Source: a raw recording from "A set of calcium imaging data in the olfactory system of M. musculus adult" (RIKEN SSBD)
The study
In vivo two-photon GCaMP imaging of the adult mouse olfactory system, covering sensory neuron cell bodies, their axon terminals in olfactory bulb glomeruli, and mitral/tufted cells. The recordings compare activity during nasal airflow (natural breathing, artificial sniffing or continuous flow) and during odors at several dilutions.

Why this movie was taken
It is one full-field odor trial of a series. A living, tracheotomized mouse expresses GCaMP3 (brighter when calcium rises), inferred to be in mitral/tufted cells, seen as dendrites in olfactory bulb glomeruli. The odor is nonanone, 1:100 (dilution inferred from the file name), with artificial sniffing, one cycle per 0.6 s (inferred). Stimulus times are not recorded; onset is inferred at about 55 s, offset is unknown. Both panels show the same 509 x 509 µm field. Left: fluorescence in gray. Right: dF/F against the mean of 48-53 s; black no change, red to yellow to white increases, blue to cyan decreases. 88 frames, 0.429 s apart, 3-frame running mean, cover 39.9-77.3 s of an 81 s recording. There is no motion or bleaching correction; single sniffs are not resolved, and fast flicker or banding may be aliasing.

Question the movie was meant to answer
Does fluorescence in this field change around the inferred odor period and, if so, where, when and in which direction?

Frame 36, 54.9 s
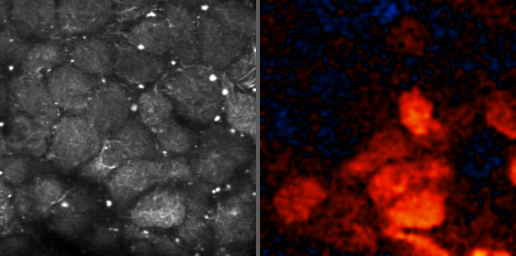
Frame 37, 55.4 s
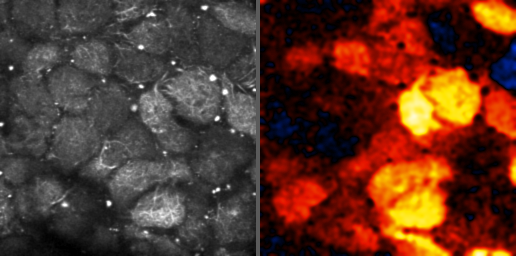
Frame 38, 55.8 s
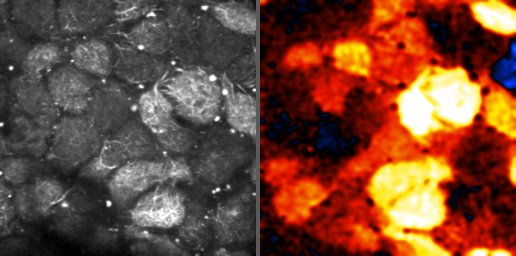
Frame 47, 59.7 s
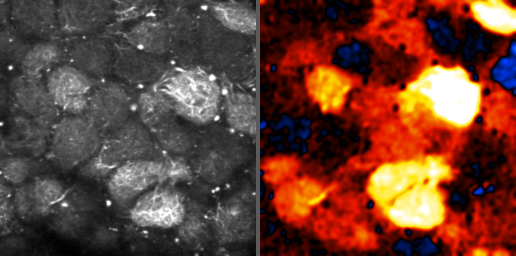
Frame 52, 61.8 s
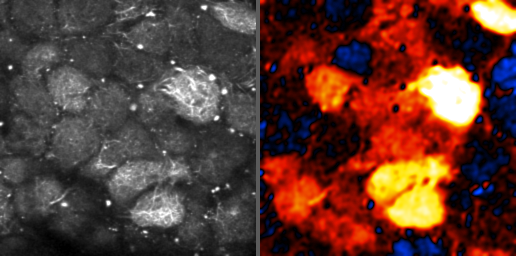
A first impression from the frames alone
Strong excitation runs smoothly into deep suppression that outlasts the odor collapse by about 10 s. Seen: it rises to about +85% at 56.2 s, falls without a break through reference near 61.6 s, reaches about -34%, and barely changes when its large neighbour shuts down at 67-69 s. From the earlier notes: both repeats fall equally far and start equally bright. Inference: resting fluorescence must include substantial tonic calcium for a loss this large. Sensory-axon depletion or desensitization that removes airflow-driven input, slow inhibition, or long after-hyperpolarization would all fit. The first would tie the suppression to the study's airflow question.

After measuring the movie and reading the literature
Odor-excited glomerulus goes dark and stays dark
In all three repeats in one mouse, one cluster of output-neuron dendrites in the smell center lights up at odor onset, dims below its resting brightness while its neighbors are still responding, and stays dim for the 9-10 seconds of recording left after those responses end; why it does so was not tested.

In the olfactory bulb each glomerulus joins the axons of one sensory-neuron type to the mitral and tufted dendrites they drive. One glomerulus at the right edge of this field turns from odor excitation to a deep, lasting deficit in 3 of 3 trials. It brightens by 88-99% at about 56 s, passes back through rest at 61.8-63.1 s, and settles about 40% below. The depth could be 24-45% or more because the detector offset is unknown.

What limits the finding comes first. All trials share one field and one odor. There is no blank, airflow-off trial, axon imaging or drug, so no cause was tested. The clip ends 9-10 s after the odor response ends, so the duration is a minimum and recovery is unmeasured, although resting brightness is equal at the start of all three trials.

Most of the deficit is in place before the large neighbor shuts down near 68 s; 6-10 points come later, perhaps partly from loss of that neighbor's scattered light. The three-frame average blurs timing by about half a second and cannot create a deficit lasting many seconds. Contrast scaling and blur can alter its size, not its sign. The excerpt hides what follows. Tissue just below dims 8-11% and one bordering punctum 7-9%, so a small local focus change remains possible, but borders stay sharp and the main loss is several times larger.

Two comparisons give it meaning. The glomerulus directly above is also suppressed during odor but returns to rest as the odor response ends, so brief and lasting suppression sit side by side. Of 16 excited regions, only two, this one and a dim one cut by the bottom border, are below rest during odor and remain there to the end in every trial.

The glomerulus is among the brightest at rest and falls to near the dimmest. I infer that it had resting calcium to lose. Adaptation of its sensory axons is my best guess, at about 40%: reduced glutamate usually accompanies such suppression, and ketone habituation is slow and peripheral. But my own test did not support this as a general rule. Once the three biphasic regions are removed, decline during odor no longer predicts later deficit, and one glomerulus declines almost completely yet ends well above rest. Resting brightness does not predict loss either. Slow inhibition and intrinsic undershoot remain open.

The nearest paper opened, PMC8059884, reports biphasic responses in 26 of 748 glomerulus-odor pairs for glutamate, with shorter odors. What remains new here is the persistence in one glomerulus beside an odor-locked one. The likely source paper could not be read and may show it.

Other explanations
1. Slow or persistent inhibition, pre- or postsynaptic (about 25%). For: other glomeruli are suppressed during odor. Against: the suppressed neighbor above recovers by offset; a slow form still fits.
2. Intrinsic after-hyperpolarisation or calcium-extrusion undershoot (about 20%). For: the lower glomerulus and one at upper left are also below -10% at both 69-71 and 75-77 s in all trials, after offset. Against: peak size does not predict deficit (Spearman -0.09 to -0.18, p>0.49), and the largest responder ends near rest.
3. Direct odorant inhibition of the receptor, first masked by excitation (about 10%). Would need slow odor clearance to outlast offset. Not tested.
4. Focus shift, drift, bleaching or display (about 5%). For: 7-11% dimming of nearby tissue and one punctum, lateral shift up to 0.85 px, no inert channel. Against: same course in all quarters of the glomerulus, sharp borders, much smaller dimming around it, equal baselines in all trials.

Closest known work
NEAREST: PMC8059884 (opened, passages). Same: biphasic excitation-suppression in glomeruli (26 of 748 glomerulus-odor pairs for glutamate), suppression below baseline, sensory adaptation proposed. Differs: odor lasts 2-4 s and suppression is scored to 0.5 s after offset. What is left as new: one glomerulus, in three repeats, whose deficit starts during a roughly 12 s odor response and lasts at least 9-10 s beyond it, beside one whose suppression ends with the odor.
PMC4585128 (opened, passages): 30 s ketone exposure lowers evoked responses for minutes, attributed to periphery. Differs: evoked response, not resting level.
PMC13116878 (opened, passages): basal glomerular activity, dependent on airflow and sensory firing, permits decreases. Differs: no such time course in passages read.
PMC6597857 (opened, passages): phasic inhalation-linked suppression; detection depends on baseline.
PMC11908152 (opened, passages): suppressed and non-monotonic glomeruli, attributed to inhibition.
PMC7335155 (opened, passages): antagonism of odor mixtures in sensory neurons.
PMC4219419, PMC6397952, PMC8127944 (opened): nothing matching in the passages returned.

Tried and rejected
Resting brightness versus late loss, 26 regions: no correlation.
Decline during odor versus late deficit, 16 excited regions: correlated, but not after removing the three regions of interest.
Peak versus late deficit: no correlation.
Single-exponential decline: overshoots the floor by 0.30-0.43, so the fall stops at a floor.
Uniqueness: rejected; the bottom-border region does the same in 3 of 3. The upper-left region goes below rest during odor but recovers by 75-77 s, so it is not persistent.
Fourth trial: not in the list.
Movement and bleaching as full explanation: rejected; a small local focus contribution is not excluded.
'Quiet' reference region: withdrawn, since it responds to odor.

